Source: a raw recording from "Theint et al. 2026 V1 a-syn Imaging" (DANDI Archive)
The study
Lewy body dementias involve alpha-synuclein aggregates in cortical neurons and impaired visual perception. Thy1-jRGECO1a mice were injected in primary visual cortex (V1) with alpha-synuclein pre-formed fibrils, which seed aggregates, or a control solution, then imaged awake through a cranial window over the following months, at rest and during visual stimulation.

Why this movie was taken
It is one of many recordings collected to compare neuronal activity between treatments and over time. It shows upper-layer V1 of an awake, head-fixed mouse facing a black screen, 2 months after injection; no stimulus is given, and the file does not state which injection it received. Left: two-photon jRGECO1a fluorescence, brighter when neurons and their processes fire. Right: the same field as dF/F against each pixel's 30th percentile, black 0% to white +88%; faint flickering grain is photon noise. Aggregates are not reported by this channel. Pixels are 1.1 µm. The clip is 59.6 s from a longer recording (raw frames 1230-1829 of 3000, 10 Hz), four raw frames averaged per frame (0.4 s), so fast events are blurred. Frames were rigidly aligned; motion in depth remains, and bleaching is uncorrected. Orientation may be rotated or mirrored.

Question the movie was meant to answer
Which cells or processes, if any, show spontaneous calcium activity, how often, and is it isolated or shared across the field?

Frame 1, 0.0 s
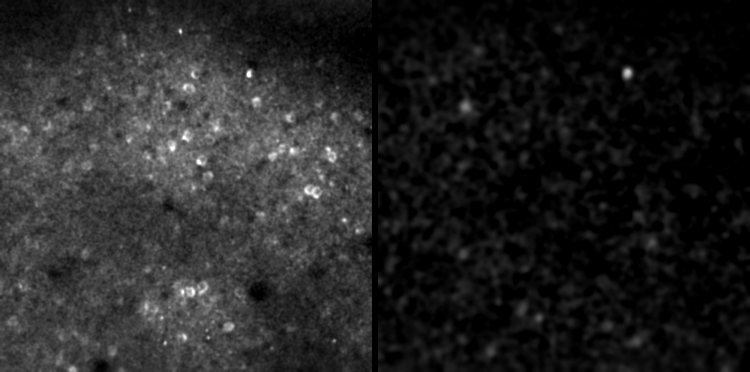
Excitatory pyramidal neurons in upper-layer V1 carry jRGECO1a here, as is typical of Thy1 lines. Action potentials open voltage-gated calcium channels, calcium binds the indicator, and fluorescence rises within tens of milliseconds; in mouse V1 it then halves in roughly 0.1-0.2 s in Thy1-jRGECO1a lines [PMC6181368] and in about 0.4 s after viral expression [PMC4846379]. A signal can therefore drop by half or more between two frames, and one that lasts longer implies continued spiking. Many somata appear as rings because the indicator fills the cytoplasm and is kept out of the nucleus. The haze between them is neuropil, the mesh of dendrites and axons, and the round dark gaps are probably blood vessels. With no stimulus, the recording probes ongoing activity driven by recurrent circuits, long-range inputs and arousal. Alpha-synuclein aggregates could alter that activity, but neither they nor the treatment can be read here.

At this moment the network is mostly quiet, with one compact body near the upper edge of the labelled tissue strongly active. It stands out in both raw fluorescence and dF/F, so its calcium is above its own baseline; its filled, small profile could be a soma cut off-centre or a thick dendrite. A dim soma to its left shows a weaker rise. Several bright rings show almost no dF/F, so their brightness probably reflects indicator level, resting calcium, or indicator that has accumulated in lysosomes and no longer responds, as known for this line [PMC6181368]. The neuropil shows no shared rise.

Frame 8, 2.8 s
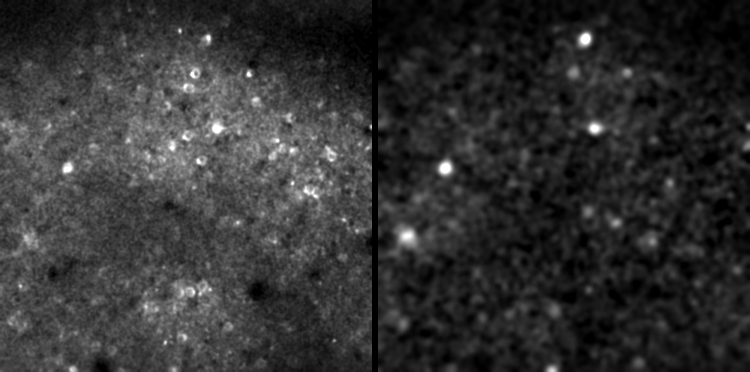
The network goes through several short activations and ends in the brief co-activation of a small group of neurons. The neuropil rises across the field at 0.4 s, when a central neuron is also active. The compact body near the upper edge then fades over about a second and is fully active again at 2.0 s, which is a second activation rather than a remnant. At 1.2 s a neuron right of centre saturates dF/F and a thin process continuous with it lights up in raw fluorescence too, probably a dendrite invaded by back-propagating spikes, while a right-edge cell fires and the haze on that side brightens.

A neuron toward the left edge flares at 2.0 s, falls to about half by 2.4 s and saturates again at 2.8 s, most simply explained by two bursts of spikes. At 2.8 s the central neuron joins it, with another at the upper margin, one at the lower margin and a hazier patch below the left cell, while most bright rings stay near baseline. The neuropil swings from about 8% below its usual level at 2.4 s to 8% above it, a strong shared rise. Common recurrent input or an arousal change could recruit such a group, but one coincidence may be chance.

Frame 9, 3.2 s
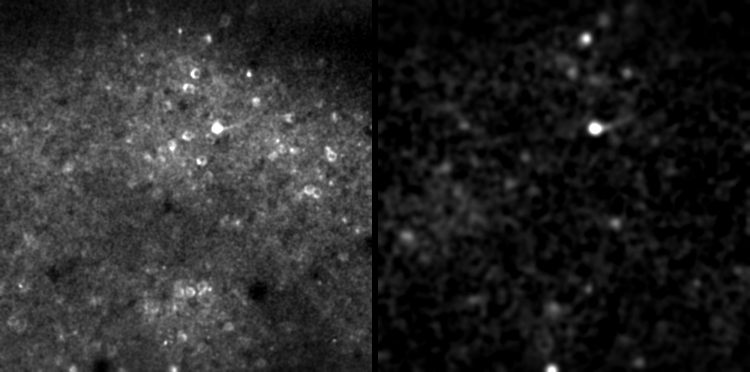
The small co-active group comes apart within 0.4 s, because its members stop firing at different times. The central neuron stays at the top of the dF/F scale, and a thin process running away from it toward the right now lights up in both raw fluorescence and dF/F. This is probably a dendrite: a strong burst can send action potentials back into it, opening voltage-gated calcium channels along its length. Local synaptic input could also contribute.

The left neuron drops to about a third of its signal and the hazy patch below it to about half, while the upper-margin neuron keeps most of its signal and a cell at the lower margin brightens. These different time courses argue against one sustained drive to the whole group. Falls of this size need only that spiking stopped, since the indicator can lose half its signal or more in one frame. The field-wide neuropil rise ends at the same time, lingering only around the left patch, so whatever was shared lasted no longer than about half a second.

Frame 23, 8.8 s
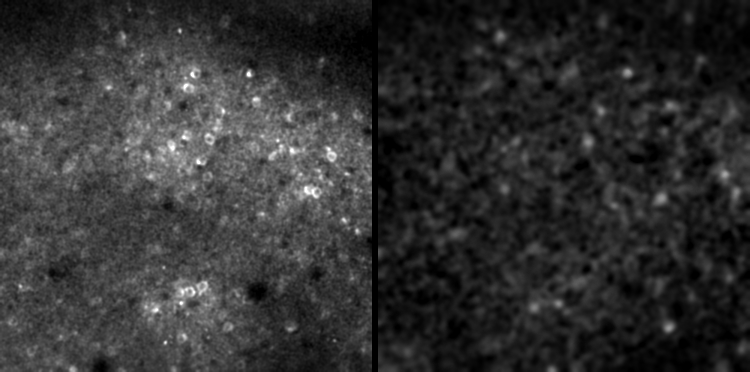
The network alternates between single-cell firing, small co-active sets and brief neuropil rises. The central neuron stays raised to 4.0 s and is back at baseline by 5.2 s, so it probably kept spiking for about a second after its peak. Its process is already dark at 4.0 s, perhaps because thin dendrites clear calcium quickly and started with a weaker signal.

At 4.8 s two adjacent lower neurons rise together, with another to their right and one right of centre. The neuropil rises at 5.6 s with few strong somata. An upper-left cell and one at the upper margin stand out at 6.0 s, and at 6.8 s, when the haze is low, a cell right of centre and one lower down. The busiest moment is 7.2 s, when nine sites are active: two upper-right neurons peak and a touching pair right of centre rises together. All are back near baseline by 8.0 s, so shared input to this set, if any, was short.

By 8.8 s the haze is high across the field with only weak somatic signals. In mouse V1, stimulus-independent neuropil signals are coherent over long distances [PMC5519560], so input spread through axons and dendrites could do this without recruiting these somata. The compact body near the upper edge peaks at 8.0 s, before the haze does, so it is not simply following it.

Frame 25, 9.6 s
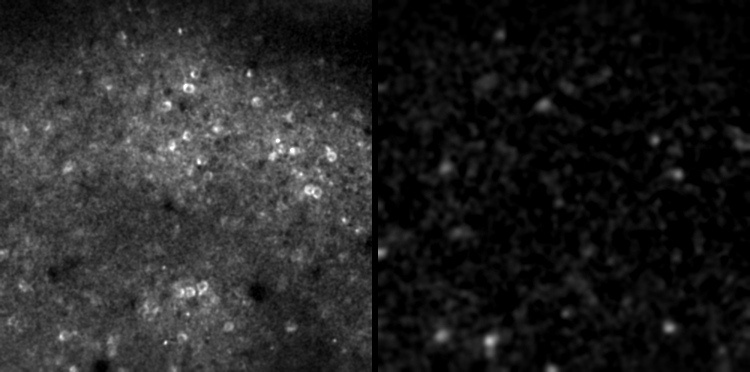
The neuropil rise ends abruptly, leaving a few separately active neurons. The haze stays raised at 9.2 s, then falls by about 7% across nearly the whole field by 9.6 s in both raw fluorescence and dF/F. Shared synaptic drive has probably ended, since the indicator is fast enough to follow such a drop within one frame. The compact body near the upper edge dims at the same moment. A small shift in depth cannot be excluded, but the resting rings keep their pattern.

Individual cells do not simply follow the haze. A lower-left neuron brightens at 9.2 s and is just as active at 9.6 s, when a neighbour to its left and an upper-central neuron rise. A right-edge cell peaks at 9.2 s and is mostly gone by 9.6 s. Right of centre, a compact body and an elongated patch extending below it are raised together, then only the body remains. This could be a soma and its dendrite, with calcium clearing faster from the thinner process, or two separate structures.

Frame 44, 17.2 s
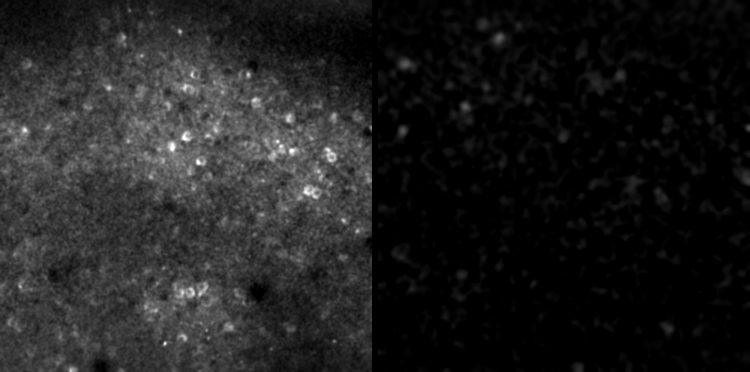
The network keeps recruiting small, changing sets of neurons, with brief lulls between them. At 11.6 s a lower neuron saturates dF/F while cells at the left and lower-left edges rise. At 14.0 s two left neurons fire together with others elsewhere, and a curved process running from one of them toward the left edge lights up along its length, probably a dendrite carrying back-propagating spikes or local input. At 15.6 s a lower-margin neuron saturates.

At 16.0 s two touching neurons right of centre are strongly active together, with several weaker ones around them; by 17.2 s all are near baseline. This pair also rose together at 7.2 s, so they are coupled more often than one chance overlap. They are not locked: one fired alone at 10.8-11.6 s and the other at 13.6-14.0 s. Shared local input could recruit both at times, with each cell's own inputs doing so at others. Two adjacent bright rings farther right also take turns, one at 13.6 s and its neighbour at 16.0 s, so bright resting rings can fire.

The haze is higher around 11, 13.6 and 16.4 s and lower between, but the pair are already rising together at 15.6 s, when it is only average.

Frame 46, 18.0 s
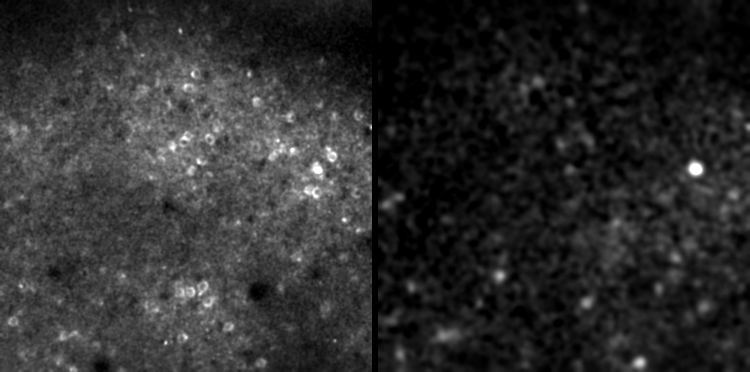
One neuron toward the right fires what is probably a strong burst of spikes, the clearest single-cell event of these moments. Its soma is near baseline at 17.2 s, already weakly raised at 17.6 s and at the top of the dF/F scale by 18.0 s, so spiking probably began sparsely and then built into a burst that drove rapid calcium entry through voltage-gated channels. The bright rings above and below it show no comparable rise and keep their outlines, so the burst is not shared by these neighbours and is not a change of focus. A faint streak just below the soma could be a dendrite, but its connection is unclear.

Around it, the neuropil recovers from its low point at 17.2 s, first mainly in the upper right, then more widely, to about 6% above its usual level. A cell right of centre is raised only at 17.6 s; several weaker lower cells appear at 18.0 s. Shared synaptic drive or arousal could lift both the haze and these weaker cells, while the strong burst depends on that neuron's own input or excitability.

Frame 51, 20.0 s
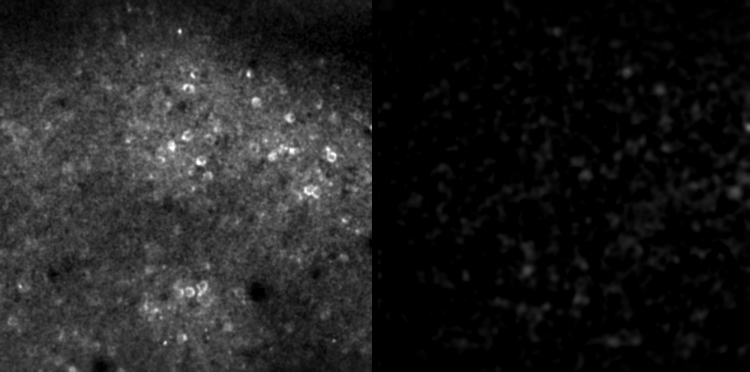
The network runs down from scattered, short activations to near silence. The strongly firing neuron toward the right falls to about half its signal at 18.4 s and is close to baseline by 18.8 s, as expected when calcium is pumped out after a burst. Its neighbours' rings keep their outlines meanwhile.

Other neurons take turns. At 18.4 s two near and right of centre are raised, one of them a member of the touching pair, now active without its partner. A lower cell active at 18.0 s gives way to a faint star-like patch, possibly its proximal dendrites. The ring just above the strong cell brightens at 18.4-18.8 s, as that cell fades. Two upper-right cells rise together at 19.2 s, but only one clearly persists at 19.6 s, suggesting separate firing rather than sustained shared drive.

The neuropil dips at 18.8 s, partly recovers, then falls across the field by 20.0 s, when no soma is strongly active. Haze and somata reaching a low together suggest reduced synaptic drive, since the pattern of resting rings stays visible.

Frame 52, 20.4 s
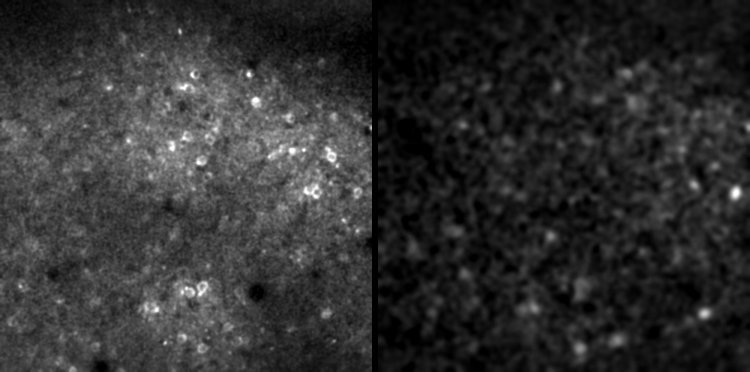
The network comes out of its near-silent moment within 0.4 s, with the neuropil rising from about 5% below to 7% above its usual level across the field and a few neurons rising well above it. The strongest is a cell near the right edge. It was already faintly raised at 20.0 s, when almost everything else was at its lowest, so its firing probably began before the shared rise and then built into a stronger burst. A compact cell at the lower right and two near the lower margin also appear, while most bright rings gain little, so recruitment is selective.

Renewed shared synaptic input or arousal could lift the haze and bring these cells to threshold. A small movement in depth could add to some of the weaker changes, as a few upper and right-of-centre rings look different, but most resting rings keep their shape and contrast while the haze rises, so a change of focus is a poor explanation for the whole event. The quick rebound makes the 20.0 s low point look less like a lasting loss of drive.

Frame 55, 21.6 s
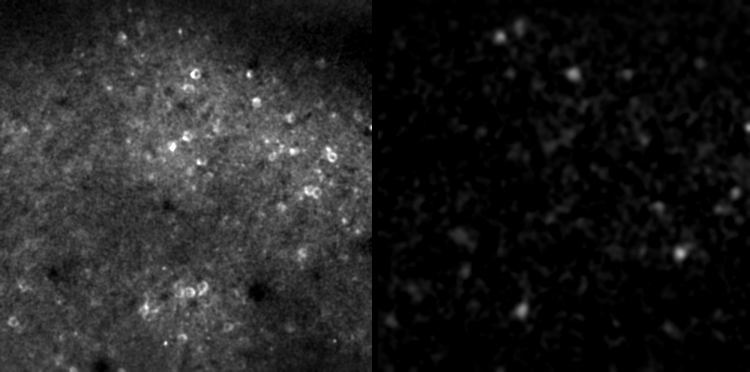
The neuropil's shared rise peaks and collapses within about a second, while a few neurons carry longer, separate signals. The right-edge neuron reaches its strongest signal at 20.8 s, is near 60% of it by 21.2 s and about a third by 21.6 s. That is slower than the indicator needs after a single burst, so its spiking probably tapered off rather than stopping at once. The compact lower-right cell, by contrast, is gone by 20.8 s.

Two neurons below and to the left of the right-edge cell appear at 20.8 s as a star-like patch and an oblique streak, then as compact bodies at 21.2 s. Nearby rings keep their outlines and the lower soma stays recognisable in raw fluorescence, so this is probably calcium in dendrites and soma together that clears first from the thin processes, although some of the surrounding signal is the shared haze. Both are still raised at 21.6 s, one weakly.

By 21.6 s the haze is low, yet two upper-left cells, an upper central ring and a lower cell rise. Each starts as the shared signal disappears, so they probably fire on their own inputs.

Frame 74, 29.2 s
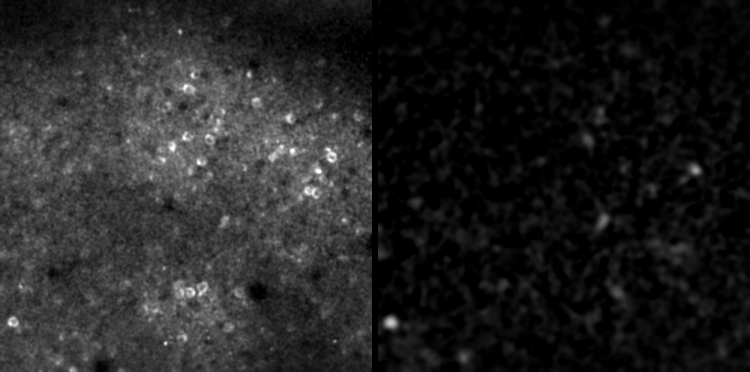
The network passes through another short spell of broader activity, then returns to sparse firing by a changing set of neurons. At 22.8 s the neuropil is raised, and a central neuron, two lower ones and a lower-left cell stand out. By 24.0 s the haze is weaker and the central neuron is at baseline, but an upper central cell has joined. In between, at 23.6 s, the touching pair right of centre is again active together. Shared synaptic input or arousal may lift excitability, with each cell's own inputs setting when it fires.

From 25.6 s the haze is mostly average or low, yet neurons still fire. At 27.6 s it reaches its lowest level of this stretch, and one upper central ring flares alone, the most isolated event here. Two adjacent right-hand cells are raised together at 26.8 and 28.4 s, though the left one dominates at 28.0 and 28.8 s, so they are partly coupled but not locked.

The lower-left cell, raised at 22.8-24.4 s and silent at 25.6-27.6 s, saturates at 28.4 s and declines through 29.2 s. A fall this slow suggests spiking continued for about a second, without a field-wide rise.

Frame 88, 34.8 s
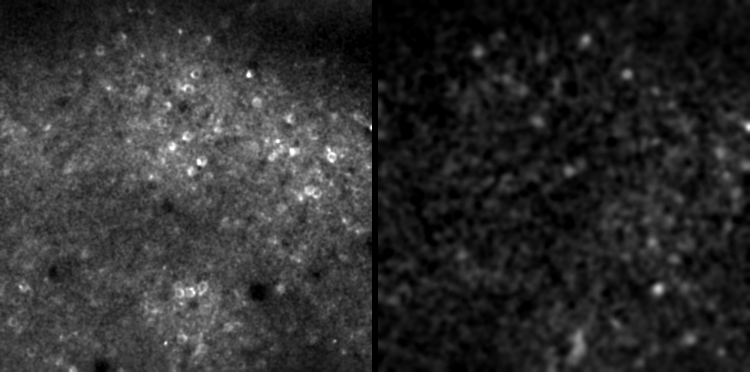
The network produces one multi-cell episode, sinks to a low, then builds into a broader, uneven neuropil rise. The lower-left cell falls by 29.6 s but rises again at 30.0-30.4 s, a second burst, before reaching baseline by 31.2 s. A left-edge neuron above it is active from 29.6 to 30.8 s, its soma first surrounded by haze that may be its own processes. At 30.4 s these two overlap with four or more neurons at and right of centre. Most of the others are gone by 30.8 s, so any common drive was brief.

After a low at 31.2 s, a lower neuron flares alone at 32.4 s and an upper-margin one at 33.2 s. At 33.6 s a right-edge cell rises within a patch of brighter neuropil on that side. A central neuron fires at 34.0 s and, as it fades, an adjacent soma is raised at 34.4-34.8 s, so these neighbours are not locked. An elongated structure right of centre, active at 29.2 s, reappears at 34.0 s.

By 34.8 s the haze has risen most on the right and lower right, with strong signals in a lower-right cell and at the right edge. A process-like streak near the lower margin also appears, possibly an active dendrite. Regional synaptic input could explain this.

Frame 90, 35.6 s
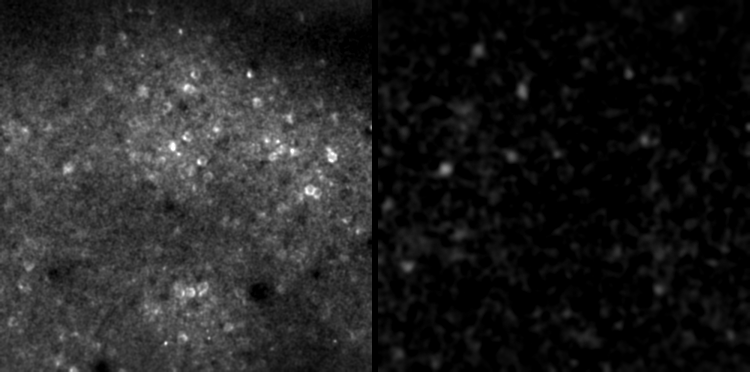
The network's uneven rise sharpens into a brief, multi-cell episode, then collapses within 0.4 s. At 35.2 s ten sites are active at once: a left neuron flares, an upper-margin cell strengthens, and the still-active lower-right cell gains a weaker neighbour. Above that pair, diffuse neuropil gives way to a local cluster of small active structures, probably dendrites or small soma profiles with calcium raised by shared local input. The streak near the lower margin has already faded, so it did not follow this group.

By 35.6 s the haze is low, most strongly on the right, and the cluster is gone. The left neuron keeps over half its signal, while the upper-margin and right-edge cells almost vanish. Loss at different rates fits neurons that stopped spiking at slightly different times, and the indicator is fast enough for the steepest of these falls. The resting rings keep their arrangement, so the simplest reading is that a shared drive ended, although a small movement in depth cannot be excluded. An elongated body among the upper rings and a lower-left cell become active only now.

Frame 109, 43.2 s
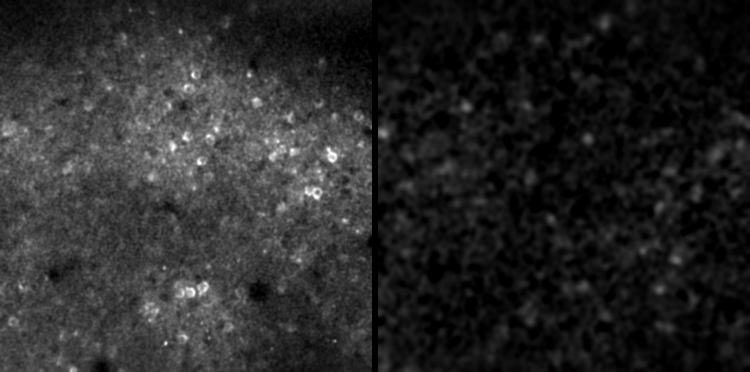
The network returns to sparse firing, and several of its strongest single-cell events come when the neuropil is low. A neuron toward the upper right peaks at 36.4 s and is still active at 36.8 s with a nearby pair below it. It falls near baseline by 37.6 s, then saturates dF/F at 40.8 s and is almost gone by 41.6 s. A short burst of spikes followed by calcium clearance fits well: the soma becomes the brightest body in raw fluorescence while nearby resting rings keep their outlines. A lower-left neuron far from it rises at the same moment and is gone as quickly. A bright right-hand ring fires at 38.4 s and a right-edge cell at 39.2 s, each with little company.

Other neurons repeat. The left neuron of 35.6 s is weakly active again at 42.0 s, and two lower-left cells take turns at 38.0 and 38.8 s.

The haze jumps up and down rather than staying raised: it is up at 37.2, 38.0, 41.6 and 43.2 s, with lows at 37.6, 39.6 and 42.4 s. The rise at 41.6 s comes with several lower cells, that at 43.2 s with almost none. Subthreshold or out-of-plane input could raise neuropil without recruiting these somata.

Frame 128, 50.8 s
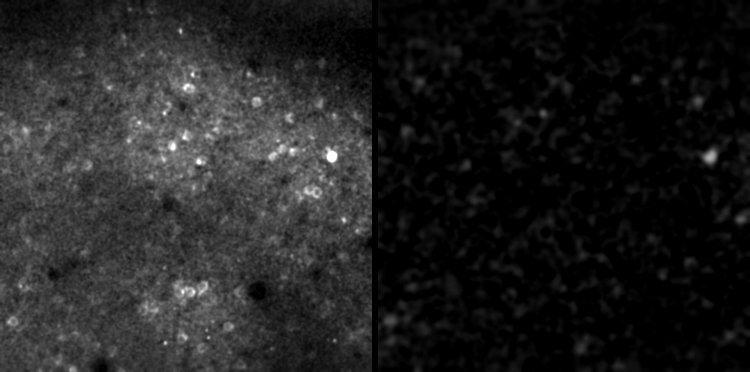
The network moves from near silence into several seconds of overlapping single-cell firing. At 44.0-45.2 s the haze is very low, with only brief upper cells and, at 44.4 s, a soma right of centre that has a faint streak running up from it, possibly a dendrite. At 45.6 s almost only a cell left of the lower ring cluster is raised. The neuropil then rises across the field at 46.8 s together with a lower-margin and an upper-left neuron; a ring in the lower cluster joins at 47.2 s, as the haze drops.

At 47.6-49.2 s right-hand neurons overlap: one ring fires twice, and two close neighbours below it are active together at 48.0 and 49.2 s, though one carries most of the signal in between. The longest event belongs to a lower-margin neuron, which is raised from 48.4 to 50.4 s and repeatedly nears the top of the dF/F scale. That far outlasts indicator decay, so it was probably spiking throughout.

As it falls silent, a bright ring farther right, briefly active at 49.6 s and quiet at 50.4 s, fills in at 50.8 s although the haze has dropped. Because its resting signal is high, a moderate dF/F represents a large absolute rise.

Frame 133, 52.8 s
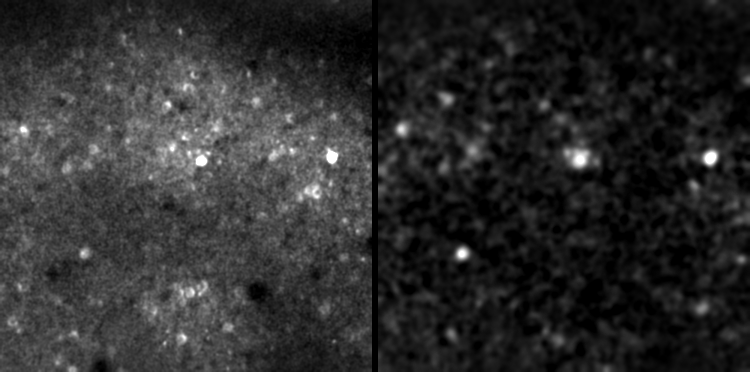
The network shifts from near-isolated firing to a busy overlapping sequence, as neurons join and leave at different times. An upper-left cell is active from 51.2 to 52.4 s, and an upper-right neuron peaks at 51.6 s. A soma beside a probable vessel fires at 51.6-52.0 s, then is almost gone. A lower-left neuron instead builds from 51.6 to 52.8 s while the haze rises, falls and rises again, so spikes are probably adding calcium faster than it is cleared. A left-edge cell also stays active throughout.

By 52.8 s two bright resting rings, one central and one toward the right, fill in and reach the top of the dF/F scale. The central one climbs steadily from 51.6 s. The right-hand one flickers, weak at 51.2 and 52.0 s and stronger at 51.6 s, before its large final rise, which suggests short bursts and then intense spiking. The halo around the central soma may be its proximal dendrites. Shared input or arousal could raise excitability, but the staggered onsets argue against one synchronous event. The resting pattern changes very slightly here, so a small depth shift may colour the weaker signals.

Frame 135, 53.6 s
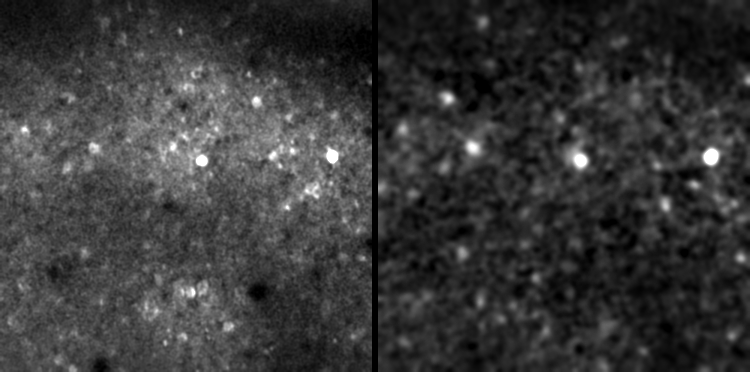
Two neurons keep firing strongly while the field around them makes its largest shared rise so far. The neuropil falls back at 53.2 s, then jumps by 53.6 s to about 12% above its usual level, with twelve sites active at once, the most to this point. Shared synaptic input or arousal is the likely cause: most resting rings stay in place and keep their contrast, although their pattern is slightly changed and a small depth shift may contribute. The central and right-hand somata stay near the top of the dF/F scale through both the dip and the rise, which supports real, probably repeated spiking. The small signals around the central soma change from a cluster to a short extension and then a one-sided haze, which would fit calcium in its proximal dendrites.

At 53.2 s an upper right-of-centre neuron flares with a thin process running down from it, probably a dendrite invaded by back-propagating spikes; the process fades by 53.6 s as the soma weakens. Two neighbouring left neurons also appear together, but only one continues and brightens, so they separate quickly.

The lower-left neuron drops to about a quarter of its signal by 53.2 s and rises partly again at 53.6 s, as if its spiking paused.

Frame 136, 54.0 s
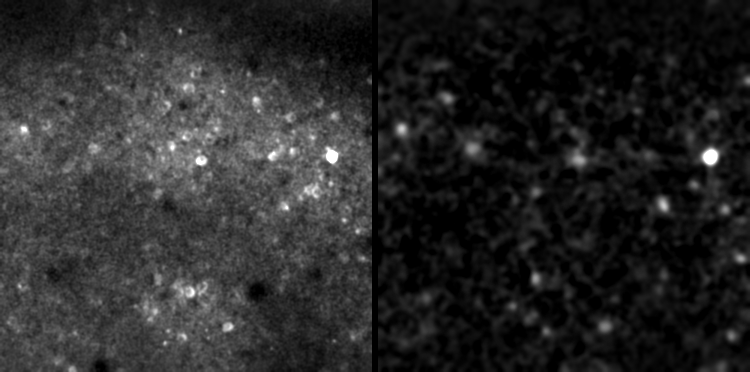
The shared rise ends within 0.4 s, and the two long-firing neurons part company. The right-hand neuron stays at the top of the dF/F scale, so it is probably still spiking, while the central neuron drops to about half its signal and shows a ring again around its darker nucleus. They were therefore co-active for more than a second without being locked to the same drive. Two left-side neurons also dim, but the left-edge cell holds its signal as the haze around it falls, and weak signals appear in a lower central cell and a lower-margin cell.

Calcium clearance after the central burst explains its fall, since the indicator halves in a few tenths of a second once spikes stop. The neuropil falls across the field at the same moment, from about 12% to 2% above its usual level, as expected if a common input has ended. The right-hand neuron's persistence shows that this loss of drive did not silence every cell, so its own inputs or excitability must sustain it. A slight depth shift cannot be excluded at this moment but is not needed.

